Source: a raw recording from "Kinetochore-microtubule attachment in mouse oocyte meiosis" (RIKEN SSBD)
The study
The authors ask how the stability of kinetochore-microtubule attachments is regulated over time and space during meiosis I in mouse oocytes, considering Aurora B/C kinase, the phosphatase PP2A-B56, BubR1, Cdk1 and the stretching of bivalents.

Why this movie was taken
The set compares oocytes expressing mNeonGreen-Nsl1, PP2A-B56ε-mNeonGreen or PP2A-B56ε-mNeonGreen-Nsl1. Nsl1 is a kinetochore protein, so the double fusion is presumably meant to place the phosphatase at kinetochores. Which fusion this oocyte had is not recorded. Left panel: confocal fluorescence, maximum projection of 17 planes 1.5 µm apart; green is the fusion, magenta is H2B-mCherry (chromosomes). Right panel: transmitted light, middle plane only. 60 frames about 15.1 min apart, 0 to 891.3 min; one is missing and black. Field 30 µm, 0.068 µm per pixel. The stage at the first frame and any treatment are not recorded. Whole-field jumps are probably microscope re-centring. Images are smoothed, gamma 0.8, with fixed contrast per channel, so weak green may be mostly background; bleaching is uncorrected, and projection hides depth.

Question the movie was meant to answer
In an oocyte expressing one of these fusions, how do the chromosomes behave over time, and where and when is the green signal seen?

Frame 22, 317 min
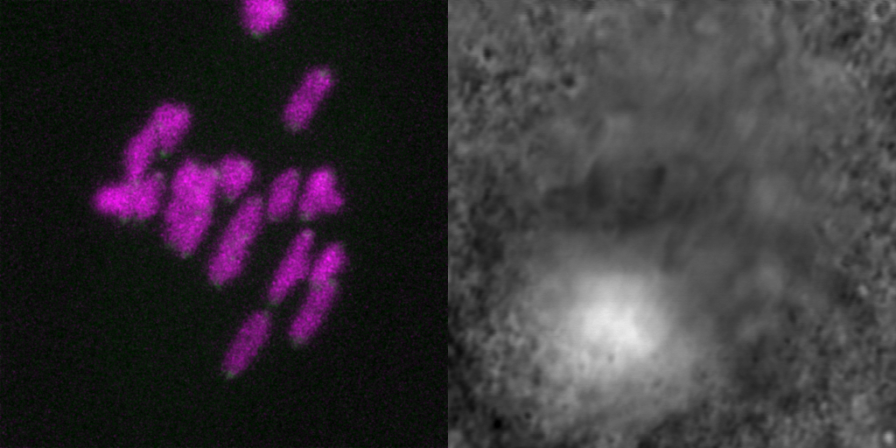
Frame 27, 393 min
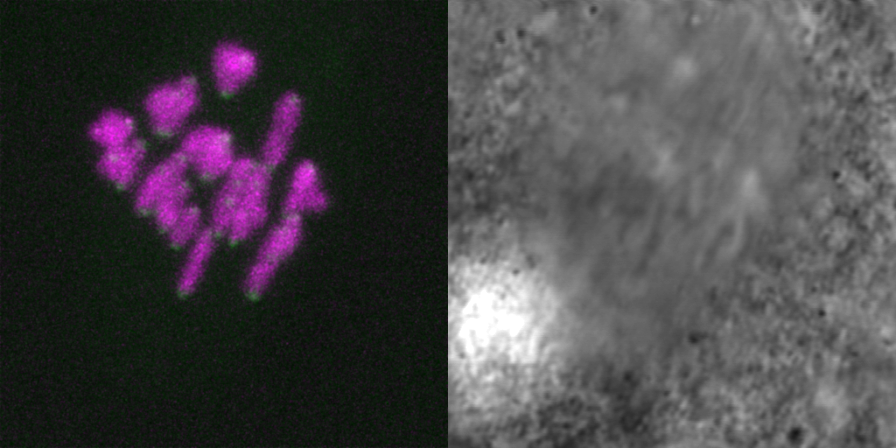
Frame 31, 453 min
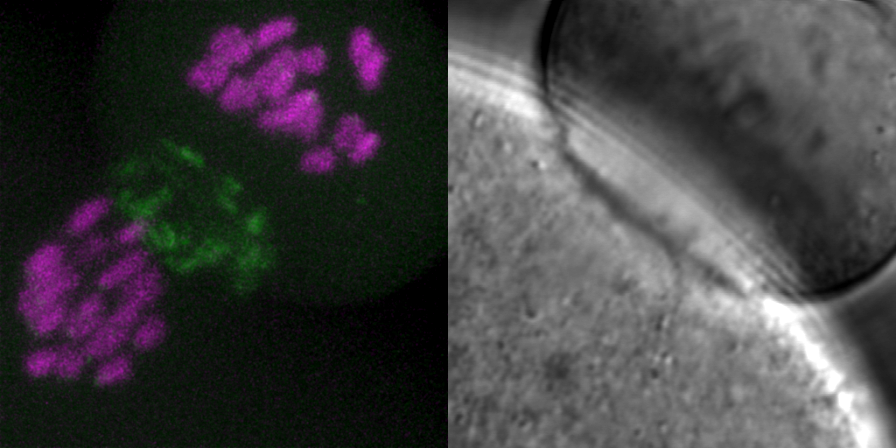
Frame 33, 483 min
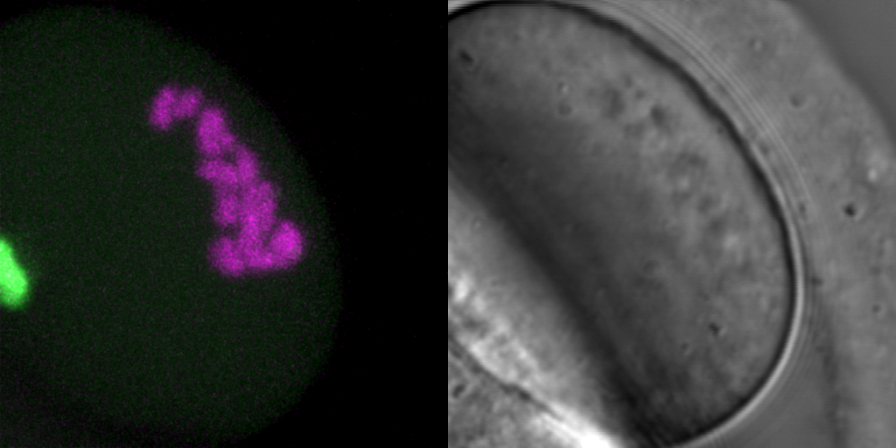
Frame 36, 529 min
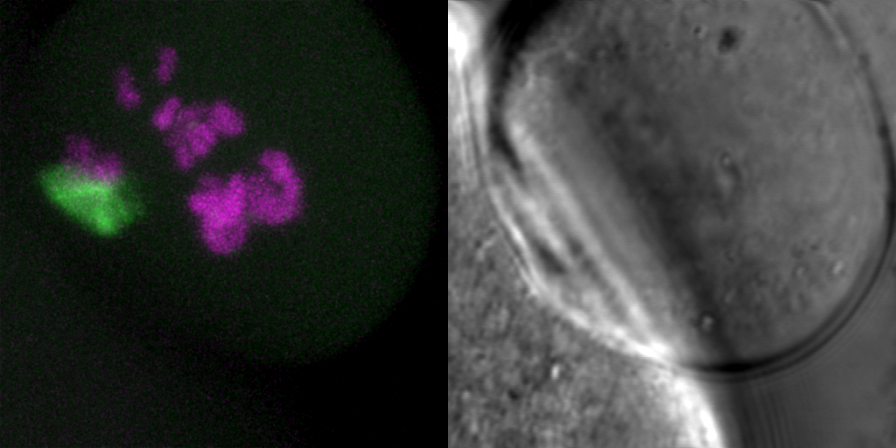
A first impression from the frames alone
Anaphase I within about 30 minutes of a frame with one bivalent clearly off the plate. Frames: at 423 min most bivalents form a tight group, but one compact bivalent sits about 8-9 µm poleward, with one fusion focus facing the plate and one facing away. At 453 min two chromosome sets are about 18-19 µm apart; 438 min is missing. This bivalent had approached, touched the group at 408 min, then separated again. Established: the oocyte checkpoint tolerates some misalignment. Inference: it was bi-attached but off-centre, or the checkpoint was weakened, possibly because a phosphatase-bearing fusion stabilised its attachments. It may also have aligned unseen in the gap.

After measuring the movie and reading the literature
Egg may divide before last chromosomes line up
In one mouse egg, division began within 30 minutes of a frame showing one chromosome pair still off-centre, and one of three other eggs behaved similarly; mouse eggs are already known to tolerate late alignment.

In the first division of a mouse egg, paired chromosomes (bivalents) gather midway between the spindle poles before homologues separate. The deciding test cannot be run: the 438 min frame is black, and checkpoint proteins and microtubules were not imaged. What follows concerns one event in one oocyte, with a loose parallel in one of three others.

Seen: at 423 min a compact bivalent is separate from the group, and at 453 min two sets lie 20.1 µm apart. Two details in the first reading need correcting. The bivalent is 7.7 µm from the centre of the others, but only 4.1-5.7 µm is poleward; measured against its own column of the plate it is about 6.4 µm poleward. Other chromosomes reach 5.3-5.7 µm poleward too, so it is displaced locally from a loose, tilted plate and is not an extreme outlier. Nor did it retreat: its offset shrank from 9.2 to 7.7, about 6.1 and 4.9 µm.

Its main kinetochore foci lie 3.4 µm apart at 42 degrees, near the spindle axis of about 42-50 degrees, and farther apart than before. I infer bi-orientation. Against full tension, three elongated bivalents at 393 min had foci 4.7-5.1 µm apart. At its earlier pace it would not have reached the centre by 438 min, and comparison with L17 suggests anaphase began soon after 423 min, but a faster unseen arrival remains possible. The two sets have similar areas (67.6 and 66.1 µm²) though different summed intensities, so a single-chromosome error would be missed.

L8 has chromosomes about 7 to 11 µm off along the axis at frame 33 and separating chromosomes 20 min later, with no missing frame. However, at least one of its displaced objects has both foci facing the near pole, and frame 34 may already be anaphase, so it is not the same clean case. L3 and L17 aligned first. Projection hides depth and could confuse tilt with misalignment; it cannot create the separate object.

Untested: cause. Fusions are unrecorded and there is no uninjected control, so 2 of 4 says nothing about the phosphatase. The explanation is also unnecessary: PMC6416240 and PMC3898714 describe late congression during cyclin B1 destruction and tolerance of a few misaligned bivalents, although PMC3220673 found that one bivalent in half an oocyte keeps the checkpoint active.

The source paper was readable only as an abstract, which does not report this. I judge this an ordinary example of known tolerance, at about 60%.

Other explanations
1. It reached the plate unseen between 423 and 438 min, and anaphase followed. For: missing frame; already approaching; two other oocytes aligned first. Against: needs about three times its earlier speed. Probability 0.25. Even so, it was off the plate in imaged frames 22-27 and 29.

2. Fusion effect: a phosphatase-bearing fusion stabilised attachments or weakened the checkpoint. For: such fusions are in the set. Against: fusion unrecorded, no uninjected control, and tolerance is reported without a fusion. Untested; probability 0.05.

3. Mono-oriented, lateral or weakly attached bivalent that escaped the checkpoint. For: compact shape, less stretch than neighbours, and an L8 object with foci facing one pole. Against: two foci along the axis, rising separation, near-equal set areas. Probability 0.08.

4. Projection or excerpting. Projection hides z, so the true offset can only be equal or larger, but it can make lateral displacement or plate tilt look like misalignment. The missing frame could create the apparent absence of alignment. It cannot create the separate object. Probability 0.02 for a pure artefact.

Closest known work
Nearest: PMC6416240 (passages opened). Same: mouse meiosis I; misaligned chromosomes readily seen at 5.5 h after GVBD with cyclin B1 destruction under way; bivalents often not fully congressed until 1 h before anaphase; it cites Lane 2012, Sebestova 2012, Gui and Homer 2012 and Nagaoka 2011 that a few erroneous attachments do not inhibit anaphase. Differs: here the off-plate frame is at most 30 min before separated sets, in an oocyte with a kinetochore-linked fusion. What is left as new: only one more single-oocyte example, with a missing frame.

PMC3898714 (passages opened): states that meiosis I is unaffected by rare achiasmatic chromosomes or misaligned bivalents and that the checkpoint response to a few is weak. Differs: tests univalents and cohesin.

PMC8280194 (passages opened): securin and cyclin B1 destruction start before full alignment. Differs: not about one bivalent.

PMC3220673 (passages opened), counterpoint: a single bivalent in half an oocyte keeps the checkpoint active. Differs: bisected oocytes, not a displaced bivalent in an intact spindle.

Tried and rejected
Watershed counting of bivalents split elongated and merged crowded ones; its frame-29 axis rested on one object (-8 deg), so the structure tensor and foci were used. A radial exclusion of the bivalent in a check left some of its own pixels in the 'same-column' maxima; a check repeated frames 26, 27 and 29 excluding the whole component, and offsets were unchanged. The automatic pair in frame 28 took a neighbour's focus; a hand-chosen pair gave 2.2 µm at 45 deg against an axis of 28 deg, with uncertain assignment. Counting 20 chromosomes per set was not possible. Green brightness was not used to identify the fusion, because contrast is set per movie. L8 frame-35 k-means sets are unreliable because one set leaves the field. Title searches for Lane 2012 and Kolano 2012 returned neither.

